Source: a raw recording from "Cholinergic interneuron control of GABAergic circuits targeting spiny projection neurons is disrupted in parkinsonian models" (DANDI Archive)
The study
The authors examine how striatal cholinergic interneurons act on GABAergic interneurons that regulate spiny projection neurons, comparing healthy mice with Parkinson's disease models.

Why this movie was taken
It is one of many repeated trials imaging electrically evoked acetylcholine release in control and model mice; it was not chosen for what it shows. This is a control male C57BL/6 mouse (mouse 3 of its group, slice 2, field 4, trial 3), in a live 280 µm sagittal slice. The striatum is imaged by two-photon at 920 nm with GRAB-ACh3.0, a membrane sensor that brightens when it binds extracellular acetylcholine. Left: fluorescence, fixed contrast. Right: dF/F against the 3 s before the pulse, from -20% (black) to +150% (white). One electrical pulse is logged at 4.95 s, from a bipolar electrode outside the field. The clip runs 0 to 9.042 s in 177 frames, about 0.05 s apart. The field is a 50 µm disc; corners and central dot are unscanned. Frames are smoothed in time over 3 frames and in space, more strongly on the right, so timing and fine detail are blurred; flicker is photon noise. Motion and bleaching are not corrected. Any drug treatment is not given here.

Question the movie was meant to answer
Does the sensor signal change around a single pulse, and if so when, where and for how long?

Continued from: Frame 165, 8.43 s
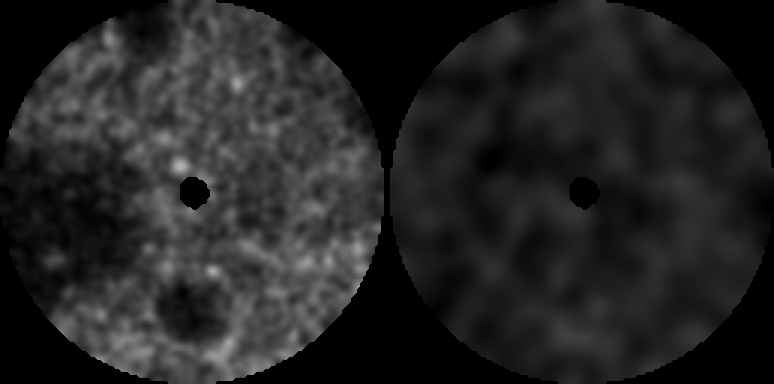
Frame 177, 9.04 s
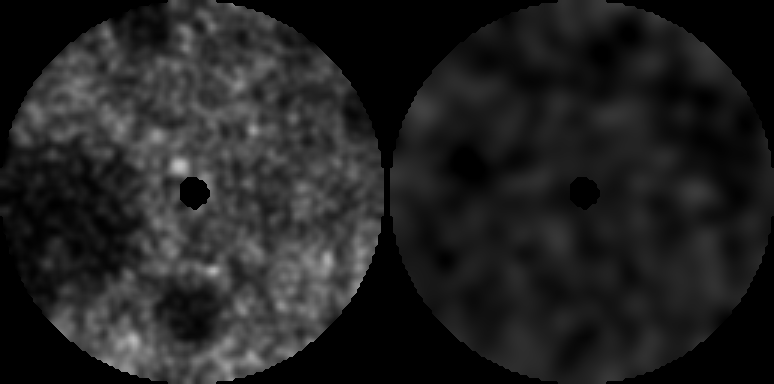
Acetylcholine signalling stays essentially at rest to the end of the recording, about 4.1 s after the pulse. The small shared rise of the neuropil lingers near 0% at 8.48 s and is gone by about 8.6 s, after which GRAB-ACh3.0 dF/F again averages about 3% below baseline, with no larger release and no shared dip that deepens. The clearest local low, at the margin of the large gap at 8.94 and 9.04 s, is absent at 8.63 and 8.73 s. It lies where photons are few, and the two averages share a frame, so it is poor evidence for a local loss of transmitter. The gaps and the punctum beside the centre hold their places.

In this trial, then, one pulse evoked one brief acetylcholine transient throughout the responsive neuropil: up within about 0.1 s, mostly gone by 0.45 s and near baseline by 0.75 s. That fits synchronous release from dense cholinergic axons and rapid removal, probably by acetylcholinesterase. A single trial cannot separate direct axonal excitation from circuit recruitment, or exclude a small change in cholinergic tone afterwards.

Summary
This striatal neuropil is densely supplied by cholinergic axons, and GRAB-ACh3.0 on its membranes reports the acetylcholine they release. From 0 to 4.83 s no spontaneous release stood out; mean dF/F only drifted from about 6% to -1%, probably bleaching. A synchronous volley after the logged 4.95 s pulse then raised acetylcholine throughout the responsive neuropil. The first rise appears at 4.88 s because averaging mixes in the next frame. Mean dF/F peaked at about 85-90%, at 4.98 s near the centre and 5.03 s farther out, a lag that recurs in other trials and that scan order explains better than spread. Gaps gained little light and look weaker still because dF/F is damped in dim tissue.

Removal soon dominated: mean dF/F fell to about 36% (centre) and 49% (outer) by 5.14 s, 15% by 5.39 s and 2% by 5.70 s. In striatal slices a drug that inhibits acetylcholinesterase prolonged evoked GRAB-ACh3.0 signals without changing the single-pulse peak (PMC13449880), so this enzyme probably sets much of the pace here; sensor unbinding probably shaped the tail. From about 6.2 to 9.04 s the signal lay 2-3% below baseline, close to the continued drift, apart from a brief shared rise of 4-5 points near 8.43 s.

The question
Yes: the sensor signal changes around the pulse, and this movie answers clearly for one trial. The rise starts in the 4.88 s frame, becomes unmistakable at 4.93 s and peaks at 4.98-5.03 s. It occupies nearly all sensor-bearing neuropil. In each region it halves in about 0.13 s, is mostly gone by 5.39 s and is near baseline by 5.70 s. The tissue does not move, and the quiet frames before 4.83 s argue against ongoing activity. That quiet is meaningful: in another trial on the same tissue, a spontaneous rise of about 28% along one side of the field was plainly visible 0.3 s before the pulse.

Onset finer than about 0.1 s and small later changes in tone remain unresolved. One trial cannot show reliability, or whether axons were excited directly or through the circuit.

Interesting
1. The response is broad but stably patchy. Spots in the outer neuropil and at the smaller gap's rim reach about 120%, against about 85% at the same distance from the centre, and the pattern recurs in another trial on the same tissue (correlation 0.65, against about zero for resting frames). I am fairly sure the pattern is real, but not of its cause: denser release, more responsive sensor or less unresponsive fluorescence. Saturating the sensor with applied acetylcholine and dividing that map out would test this.

2. No clear pause or rebound follows the transient. Cholinergic interneurons can pause after thalamic excitation in slices (PMC12187130), but here the slight late deficit is within about a percent of the pre-pulse drift. Either no pause occurred or resting acetylcholine is too low for one to show. No-pulse trials, a muscarinic antagonist to reveal the sensor's unbound level (it would also block autoreceptors), and recordings from interneurons would help.

3. A resting bright spot inside the large gap responds to the pulse and stays high until about 5.65 s. It could be a sensor-bearing process crossing a soma, axon bundle or vessel. It responds again in the other trial, so the structure is probably real, but its slow decay does not recur and may be noise. A z-stack with structural labelling and more trials would settle this.

